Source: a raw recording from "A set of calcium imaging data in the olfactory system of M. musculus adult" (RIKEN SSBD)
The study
In vivo two-photon GCaMP imaging of sensory neurons, their axon terminals in olfactory bulb glomeruli, and mitral/tufted cells, comparing activity during different kinds of nasal airflow and during odors at several dilutions.

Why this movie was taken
It is one trial of a guaiacol/acetophenone series recorded under continuous or periodic airflow. Here the odor is acetophenone 1:100 with continuous airflow instead of artificial sniffs (both inferred from file labels; the odor itself may be pulsed). The signal is thought to come from mitral/tufted cell dendrites in glomeruli (inferred); the GCaMP variant is not recorded. Both panels show the same 509 x 24 µm strip, 0.66 µm per pixel. Top: fluorescence, gray, lightly smoothed. Bottom: dF/F against the mean of 47-52 s, 4 µm blur: black no change, red +30%, yellow +80%, white +150% or more, blue -25%, cyan -50%. 207 frames, 0.106 s apart, each the mean of 3 scans, cover 47.0-68.8 s of a 76 s recording. Stimulus times are not recorded; onset near 54 s is inferred from other trials of the series. Motion and bleaching are uncorrected, and detector offset is not subtracted. The trial was not chosen for its content and may be uneventful.

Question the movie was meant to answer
Does fluorescence along the strip change around the inferred odor time under continuous airflow, and if so where, when and in which direction?

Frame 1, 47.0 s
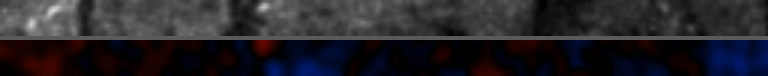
The strip probably crosses several olfactory bulb glomeruli, where mitral and tufted cells spread their apical dendrite tufts to receive glutamate from sensory axons. Each glomerulus collects axons from neurons expressing one odorant receptor, so acetophenone should drive some tufts strongly, leave others alone, and perhaps silence some through periglomerular and short-axon cell inhibition. GCaMP reports the calcium that enters these dendrites with synaptic drive and back-propagating spikes.

Normally each sniff delivers odor, and a mechanical push on the sensory neurons, in a pulse that paces the bulb. Here continuous airflow probably removes that rhythm, so the trial asks how the tufts respond to odor without it.

At 47.0 s, about 7 s before the inferred onset, the tufts appear to be at rest. Diffuse, fine-grained fluorescence fits densely packed dendrites, and the narrow dark breaks are probably vessels or gaps between glomeruli. A few brighter spots near one end could be thicker dendrites or juxtaglomerular somata. Calcium sits only slightly above or below the baseline mean in scattered patches, with the opposite end modestly low. Spontaneous activity could produce this, but so could noise or small tissue movement, especially where resting fluorescence is dim; one frame cannot separate them.

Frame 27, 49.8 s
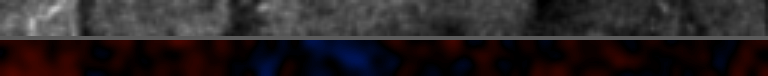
The tufts stay in their resting state, with no sustained calcium change in any part of the strip. The bright processes and dark gaps hold their positions to within a fraction of a micrometre, so tissue movement is unlikely, though small shifts in depth remain possible.

What they do show is brief activity confined to single territories. The largest comes at 48.5-48.7 s, when the last stretch rises together by about 17% for roughly 0.3 s while the tufts just past the second dark gap rise by about 10% and their neighbours do not. Weaker rises follow: the stretch between the two narrow gaps at 48.9 s, and the stretch just before the wide dark gap at 49.3 s, each by about 7%. Pixel noise would be less coherent, so this is probably shared spontaneous input: in other work, mitral and tufted cells are coupled both by gap junctions and chemically [PMC12637039]. The rises keep no regular beat, as expected if continuous airflow has removed the sniff rhythm, and they set the variability an odor response must exceed.

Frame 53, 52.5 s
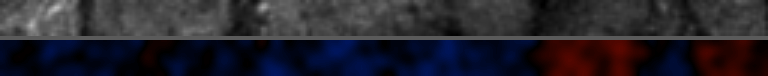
Single glomeruli now show brief calcium rises of their own, before the inferred odor onset. At 50.2 s the tufts just past the second dark gap brighten together, by about 15% on average and nearly 30% at most, over about 85 µm, the width of a glomerulus. The signal is back at or below baseline by 50.7 s, and a weaker rise of about 7% fills the same territory at 51.5 s. Its neighbours do not join in, so movement or a lamp-like change is unlikely. The rise also stops sharply where no dark gap is visible, so activity reveals a glomerular border that anatomy hides.

By 52.1 s a second territory, beyond the wide dark gap, rises by about 7% and stays up at 52.5 s, when the last stretch joins it weakly. Probably external tufted cells, known to burst spontaneously, recruit their glomerular partners through gap junctions and glutamate; sensory input driven by airflow could do the same.

The lows between rises, including the one at 49.8 s, need not be inhibition: the baseline average includes the rises, so quiet tufts fall below it.

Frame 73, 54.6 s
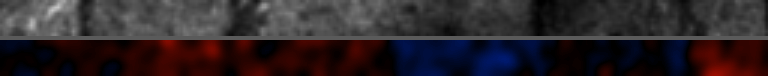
The tufts keep fluctuating glomerulus by glomerulus, and no clear odor response stands out yet, about half a second after the inferred onset. The two stretches raised at 52.5 s subside over the next second. The tufts just past the second gap rise by about 11% at 52.9 s, dip by about 8% at 53.9 s and recover by 54.3 s.

The main event comes at 54.4-54.5 s, when the tufts between the two narrow gaps brighten as a block by 10-13%, up to 30% in places, stopping at both gaps. This is that territory's largest rise so far, yet it is brief and already fading at 54.6 s. It could be the first trace of odor, but a second trial with the same odor and airflow has no such rise before its response, so spontaneous activity is likelier.

At 54.6 s the last stretch is up by about 9%, while the tufts between the hidden border and the wide dark gap have slipped to about -6%. These opposite signs meet at glomerular borders. They could be the first moments of excitation and lateral inhibition, but each change alone is within the earlier range or barely beyond it.

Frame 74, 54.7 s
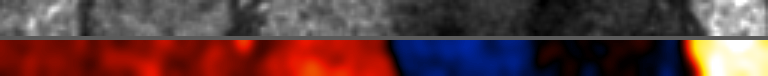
The tufts of one glomerulus now respond strongly, and this is probably the arrival of acetophenone. In the last stretch, calcium signal climbs from a modest rise to well over 100% above baseline within one frame, about 0.1 s, far beyond any earlier fluctuation. Its whole visible width brightens at once and stops at a sharp edge, as expected if sensory axons of one receptor type release glutamate onto all its tufts, with spikes and spillover spreading the excitation.

The tufts before the hidden border rise too, most strongly next to it, by about 30% or slightly more; this could be weaker receptor activation. Beyond the border, the tufts are now low as a block up to the wide dark gap, and the next stretch stays near baseline. Movement would hardly respect these borders. Lateral inhibition is now likelier for the low block, but its dip began by 54.6 s and remains shallow. The slight rises at 54.6 s may have been the response's first moments.

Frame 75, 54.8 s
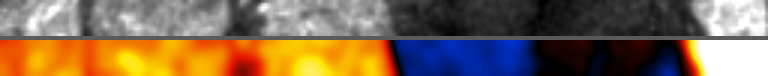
The odor response now recruits the tufts all the way from the near end to the hidden border. In about 0.1 s their calcium signal climbs from roughly 15-25% to about 55-70% above baseline on both sides of the two narrow gaps, while the second gap itself lags. Dense dendrites brightening around a quieter gap is what calcium entry would do. Several glomeruli probably receive acetophenone-driven glutamate almost together. The last glomerulus is still well ahead, at or beyond the top of the scale, so its receptor may be more sensitive, though faster onset and larger amplitude cannot yet be separated.

Beyond the hidden border, the low block deepens to about -15% as the tufts beside it rise. Stray light from those tufts would raise it, so a real loss of ongoing activity is likelier, probably lateral inhibition through periglomerular or short-axon cells. There is another candidate: in trials with artificial sniffs, this block follows the air pulses most strongly even without odor, so a small change in airflow as odor is switched in could also withdraw its drive. The next stretch stays near baseline, so the loss is selective.

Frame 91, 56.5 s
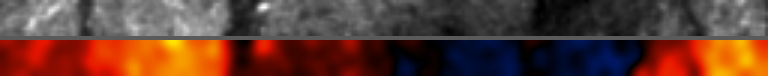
The tufts now follow a beat of about 0.6 s, so acetophenone is probably reaching the sensory neurons in pulses although the air flows continuously. The last glomerulus falls from beyond the top of the scale to about 75% at 55.3 s, returns to 137% at 55.5 s, drops to 45% and returns to 119% at 56.2 s. The near-end tufts peak with it, at about 80, 65 and 55%, and the glomerulus between the narrow gaps at about 90, 85 and 75%. The strip did not beat before the odor, and the interval equals that of the artificial sniffs in other trials of the series, so an outside pulse is likelier than a rhythm made in the bulb.

The tufts before the hidden border keep the beat but fade fast, from nearly 100% at 55.0 s to 37% and 19%, while their neighbours fade less. Adaptation of one receptor's sensory neurons, or stronger local feedback, could do this.

The block beyond the border beats in opposition: near -10% as the others surge, +17% at 55.1 s and about +5% between later pulses. Its suppression is therefore brief and repeated. The narrow zone beside the last glomerulus joins from about 55.1 s and then peaks about 0.2 s after that glomerulus in each cycle, too late for spilled light. The dim stretch sinks to about -5%.

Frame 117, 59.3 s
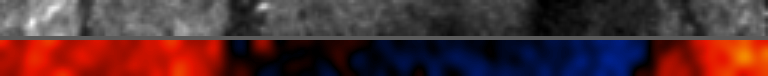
The responsive glomeruli keep rising and falling with each odor pulse, but each pulse drives them less. Five more pulses come at about 56.7, 57.4, 58.0, 58.6 and 59.2 s. The last glomerulus peaks at about 106, 93, 88, 66 and 49% and drops to 23-37% in between; the near-end tufts peak together with it, from 50% down to 34%. The glomerulus between the narrow gaps peaks at about 65 to 45% and moves slightly ahead: it falls within about 0.2 s of each peak and climbs partway back before the next pulse. A shared, pulsed drive fits this beat, while quick feedback from periglomerular cells could cut each burst short. The steady decline fits adaptation of the sensory neurons, which in other work accounts for most of glomerular habituation, though after much longer odor exposure [PMC4585128].

The tufts just before the hidden border hardly respond now, swinging only between about -10 and +15%. The block beyond it still beats in opposition, from about +8 down to -14% as its neighbours surge, which fits inhibition or lost drive timed to each pulse rather than random activity.

The dim stretch stays at -5 to -9% throughout, with almost no beat, so it is the best candidate for sustained suppression.

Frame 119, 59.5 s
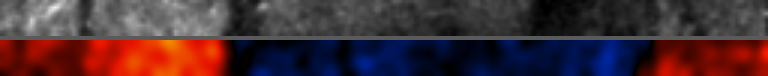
The glomeruli are between odor pulses, and each recovers from the last pulse in its own way. In about 0.2 s the last glomerulus falls from about 40% above baseline to 15%, and the near-end tufts from about 27% to 14%. These are the lows of the 0.6 s beat, close to those reached before earlier pulses or a little lower. The glomerulus between the two narrow gaps has already passed its low and climbs from about 25% to 34%, stopping at the first gap.

This is not a switch between partners: that glomerulus has fallen and recovered early in every cycle, before its neighbours. Recurrent excitation among its own tufts, or a faster release from periglomerular inhibition, could rebuild its calcium before new odor arrives.

GCaMP decays over a few hundred milliseconds or less, depending on the variant, so the falls in the other two mean that spiking and synaptic drive nearly pause between pulses. The tufts just past the second gap slip to about -5% and the block beyond the hidden border stays near -4%, both within pre-odor fluctuations.

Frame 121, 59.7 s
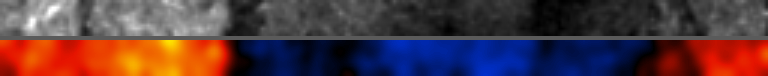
The next odor pulse arrives, and the responsive glomeruli rise together. The near-end tufts climb from about 14% to 34% above baseline and the glomerulus between the narrow gaps from about 34% to 50%, most of it in the last 0.1 s; the last glomerulus goes from about 15% to 29% and is still rising. It comes on time, about 0.6 s after the previous surge, so shared sensory drive is the simplest explanation, and continuous airflow has evidently not removed the rhythm of odor delivery.

The block beyond the hidden border falls from about -4% to -14%, as it has with each earlier pulse, ruling out a general brightening. Most of its drop comes by 59.6 s, when the glomerulus between the gaps is still at its inter-pulse level and the near end has only begun to rise. Inhibition set off by that early excitation is possible, but so is a brief loss of the airflow drive to which this block is sensitive in other trials.

The narrow zone falls from about 15% to 11% as its neighbour rises, again out of step with it.

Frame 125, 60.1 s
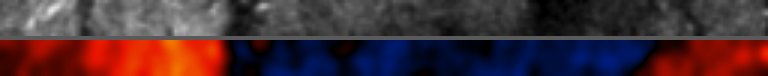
The pulse passes through the strip in a fixed order. The glomerulus between the narrow gaps peaks first, at about 50% at 59.7 s, and is down to 24% at 59.9 s. The last glomerulus and the near-end tufts peak at 59.8 s, at about 49% and 38%, and fall to 19% and 13% by 60.1 s. The tufts just past the second gap follow with a small rise to about 8% at 59.9 s, stopping at the hidden border, and the narrow zone with one to about 16%. The block beyond the border comes back to baseline last, at about 60.0 s, before dipping again. By 60.1 s the glomerulus between the gaps has already climbed back to about 35%.

The same order returned in earlier cycles, so it belongs to the glomeruli and not to chance. Differences in sensory latency between receptors, and in the timing of local feedback, could produce it.

A compact structure beside the second gap, perhaps a juxtaglomerular soma or thick dendrite, brightens by about 20% at 59.9 s, then fades. It has done so with the tufts beside it at nearly every beat, and the tissue hardly moves sideways, so real activity is likelier than a shift.

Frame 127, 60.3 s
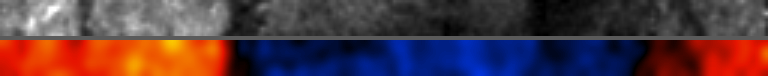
Another odor pulse arrives on schedule, about 0.6 s after the last, and the glomeruli rise together again. The near-end tufts climb from about 13% to 35% above baseline and the glomerulus between the narrow gaps from about 35% to 47%, mostly in the last 0.1 s; the last glomerulus rises more slowly, from about 19% to 28%. This is the tenth regular peak since 54.9 s. That regularity makes a paced odor or sensory drive far likelier than surges made within the bulb, and a second trial with the same odor and airflow peaks at nearly the same times.

The block between the hidden border and the wide dark gap drops to about -14%, nearly all of it by 60.2 s, just ahead of the main rise. The tufts just past the second gap go slightly low with it. Such a constant lead fits an early inhibitory effect of the first-excited tufts, or a small change in airflow that accompanies each odor pulse.

The narrow zone stays at about 10%, the low point of its own, later cycle.

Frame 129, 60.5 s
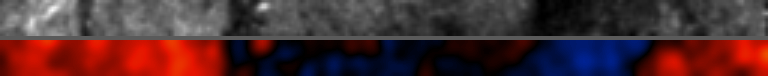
The pulse ends within about 0.2 s and the glomeruli leave it in the usual order. The glomerulus between the narrow gaps falls first, from about 47% above baseline to 26%, and the near-end tufts from 35% to 21%, mostly in the second 0.1 s. The last glomerulus peaks at about 31% at 60.4 s, its weakest peak so far, and falls to 20%. It has lost most of its early amplitude over ten pulses, as adaptation of its sensory neurons would predict, with growing local inhibition as the alternative.

The block beyond the hidden border recovers from about -14% to baseline as its active neighbours decline, and the narrow zone climbs from 10% to 17%, both in their usual phase. Relief from lateral inhibition or returning airflow drive would fit the block.

The dim stretch past the wide dark gap stays at about -8 to -9%, hardly touched by the beat, so its suppression, if real, is of a different and slower kind. The compact structure beside the second gap brightens slightly with its neighbours again.

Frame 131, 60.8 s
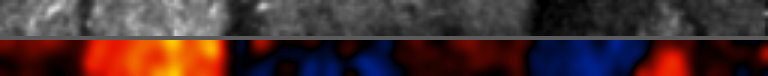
The strip reaches the low between pulses again, but this time the near-end and last glomeruli sink further than before. The near-end tufts go from about 21% to 6% and the last glomerulus from about 20% to 3%, well below the 13-18% they held in the previous two lows. Their drive is running out, either because the odor pulses are ending or because adaptation has caught up; the next pulse would be due only at about 61.0 s, so this low alone cannot tell.

The glomerulus between the narrow gaps makes its usual early recovery, from about 26% to 44%, stopping sharply at both gaps. It has climbed in this phase of every cycle, so no inhibitory exchange with its neighbours is needed: recurrent excitation or release from the feedback that ended the last burst would do. The narrow zone rises with it to about 23%, beside an almost empty last glomerulus, the clearest sign that it has its own drive.

The block beyond the hidden border rises to about +6%, as it does between pulses, and the dim stretch remains near -9%.

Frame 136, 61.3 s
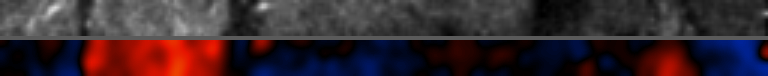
The expected odor pulse at about 61.0 s does not come, so acetophenone delivery has probably ended after ten pulses. The near-end tufts settle at about -2% and the last glomerulus at about -8%, with no further beat. Falling slightly below rest suggests their ongoing activity is lost as well as their odor drive; afterhyperpolarization, lingering inhibition or reduced sensory release could do this.

The glomerulus between the narrow gaps outlasts the pulses. It holds about 45% until 61.1 s, more than 0.6 s after the last pulse, then drops to 23% by 61.3 s, and the narrow zone eases from about 23% to 14% alongside it. With no new pulse to cut it short, the recovery that used to last a few tenths of a second becomes a longer hump. Recurrent excitation within the glomerulus, or slowly clearing odor on one receptor, could sustain it.

The dim stretch jumps from about -6% to -1% at 61.0 s, and the block beyond the hidden border stops beating near baseline. Release at the end of the odor points to real suppression of the dim stretch during it, since slow drift would not reverse so abruptly.

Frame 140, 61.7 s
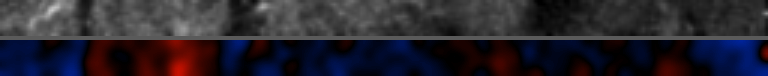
The last strongly active glomerulus is now losing its drive, so the whole strip is close to rest or slightly below it, as expected after the last odor pulse. Between the two narrow gaps, calcium signal falls steadily from about 23% to 7% above baseline in 0.4 s, with no rebound and no partner rising in exchange. A decline this smooth fits GCaMP and calcium clearing after spiking and synaptic input wane, although inhibition could also impose it.

The fall is uneven: a patch around a brighter process still holds about 38% at 61.4 s and about 16% at 61.7 s, twice its surroundings. A thick dendrite clearing calcium slowly, or a few mitral or tufted cells still firing, could explain it.

The narrow zone fades over the same interval, from about 14% to 3%, so it ends together with this glomerulus and not with the last glomerulus beside it. The last glomerulus stays near -8% and the near-end tufts at about -2 to -6%, as do the tufts past the second gap at times; bleaching may contribute.

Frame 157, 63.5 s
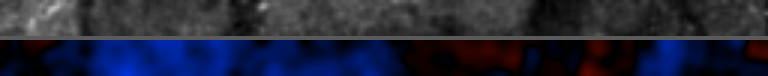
The odor-driven glomeruli have now shut down, and the last to stay active has gone below its own resting level. Between the narrow gaps, calcium signal crosses baseline by about 62.2 s and keeps sinking, to about -13% across nearly its whole width by 63.1-63.5 s. The narrow zone also turns low, near -11%, and stays there.

Meanwhile the near-end tufts and the last glomerulus, which undershot earlier, return close to baseline, so bleaching explains their lows less well than I allowed. A temporary loss of ongoing activity after strong excitation fits better: afterhyperpolarization or lingering glomerular inhibition could cause it, in sequence as each response ended. A second trial with the same odor and airflow dips in the same two places by the same amount, which makes chance drift unlikely.

Spontaneous activity persists, and the 0.6 s beat is gone. The last glomerulus rises by about 5% at 62.8 s, and just past the second gap the tufts rise by about 5% at 62.9 s, up to about 20% in places, then return to baseline and dip to about -8% at 63.5 s. The compact structure brightens with them, making real activity likelier than tissue shift alone.

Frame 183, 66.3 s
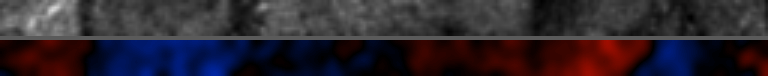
The strip has returned to ongoing activity everywhere except the glomerulus between the narrow gaps and the narrow zone, which remain suppressed. The glomerulus reaches about -15% at 64.2 s and has eased to about -8 to -10% by 66.3 s; the narrow zone stays near -10%. Several seconds is far longer than GCaMP decay and long for a simple afterhyperpolarization. Slow inhibition of the tufts or a lasting drop in spontaneous sensory input could explain it. In other work, odor suppression of mitral and tufted calcium largely survived GABA-B block [PMC8578712], so presynaptic GABA-B inhibition need not be the cause. Other territories rise meanwhile, which argues against general bleaching.

The dim stretch past the wide dark gap, low during the odor, goes the other way. After a brief rise at 64.1 s it climbs from about 3-6% to 10-12% at 66.0-66.3 s, stopping sharply at the narrow zone. The same slow climb follows the odor in a second trial with the same odor and airflow, so rebound after suppression is likelier than a chance spontaneous rise.

The tufts past the second gap dip to -13% at 63.6 s and rise to about 10% at 66.0 s with the compact structure, then subside. These resemble pre-odor fluctuations.

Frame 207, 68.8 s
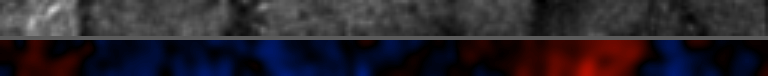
Spontaneous activity now plays over slower after-effects, with no second odor-sized response and no return of the 0.6 s beat. At 67.2 s and again at 67.5 s the tufts just past the second gap brighten together by about 10%, compact structure included, and stop at the hidden border; by 68.0 s they are below baseline. The last glomerulus goes from about -6% to 12% above baseline at 68.0 s, over 25% in places, and back by 68.4 s, so its tufts can be excited again despite their earlier undershoot.

The glomerulus between the narrow gaps stays near -9% until about 68.0 s, then eases to about -4%, consistent with slow release from inhibition or recovery of its sensory input. The narrow zone eases less, from about -10% to -6%.

The dim stretch stays raised by about 8% on average, wavering between 3 and 12%, for the whole interval, far longer than any pre-odor fluctuation. Prolonged rebound after suppression remains the likelier reading. Its raised edge adjoins the persistently low narrow zone, where tissue drift could produce both signs, but sideways drift over the whole recording is only a fraction of a micrometre.

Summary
Mitral and tufted cells probably collect sensory glutamate in these glomerular tufts, while local excitation and inhibition reshape it. From 47.0 to about 54.6 s the tufts fluctuated weakly and irregularly, glomerulus by glomerulus. At 54.7 s the last glomerulus rose by more than 100%, and by 54.8 s all tufts from the near end to the hidden border had joined at about 55-70%, while the block beyond dipped by about 15%.

The responses then beat every 0.6 s for ten peaks, from about 54.9 to 60.4 s, probably because odor came in pulses. The last glomerulus shrank from at least 150% to about 31% at its peaks; the near-end tufts shrank from about 80% to 35%. The middle glomerulus (between the narrow gaps) peaked slightly earlier, the narrow zone about 0.2 s later, and the block in opposition. The tufts before the hidden border faded within about three pulses. When no pulse came at 61.0 s, the near-end and last glomeruli were already quiet; the middle one and the narrow zone lasted until about 62 s, then sat about 10-15% below baseline for seconds. The dim stretch was low by 5-9% during the odor, was released at 61.0 s and later rose by about 8-12%.

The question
Answered for this trial. Fluorescence changes steeply near the inferred odor time: at 54.7-54.8 s it increases in the last glomerulus and in all tufts from the near end to the hidden border, far beyond anything in 47.0-54.6 s, and the increase lasts about 6-7 s, or about 1.5 s in the tufts before the border. Decreases are small: repeated dips to about -14% in the block and a sustained low in the dim stretch. A second trial with the same odor and airflow repeats the rises, the beat, both kinds of decrease and the after-effects, so chance and drift are unlikely causes. The beat is absent before and after the odor here, but in trials with periodic airflow it is present even before odor. Continuous airflow thus removes the resting rhythm, not the odor-period one. Without stimulus times or a blank trial, attribution to acetophenone is probable, not proven; a change in airflow with each odor pulse could contribute. The unsubtracted detector offset makes percentages uncertain.

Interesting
1. The tufts beat at the artificial sniff interval, 0.6 s, under continuous airflow, but only during the odor. Pulsed odor, or small airflow changes accompanying it, could do this; I am confident of the beat, not of which. Recording odor concentration and intranasal pressure, with blank pulses of clean air, would separate them.

2. Glomeruli met the same pulses differently: most faded over ten pulses, one within three, and the block fell as the others rose. Sensory adaptation, local feedback and lateral inhibition are candidates; for the block, airflow sensitivity is another. Imaging axon terminals and tufts together, with and without blocking glomerular inhibition, would tell.

3. The middle glomerulus passed from strong excitation to about -15% at 64.2 s and eased only near 68 s, while the dim stretch went from suppression to a slow rise. Both recur in the second trial, so I am fairly sure they are real; in that same stretch guaiacol drives strong excitation, so its tufts are responsive. Slow inhibition and its release, or changed spontaneous sensory input, could outlast the odor and alter the next response. Paired odor trains at different gaps would test it.

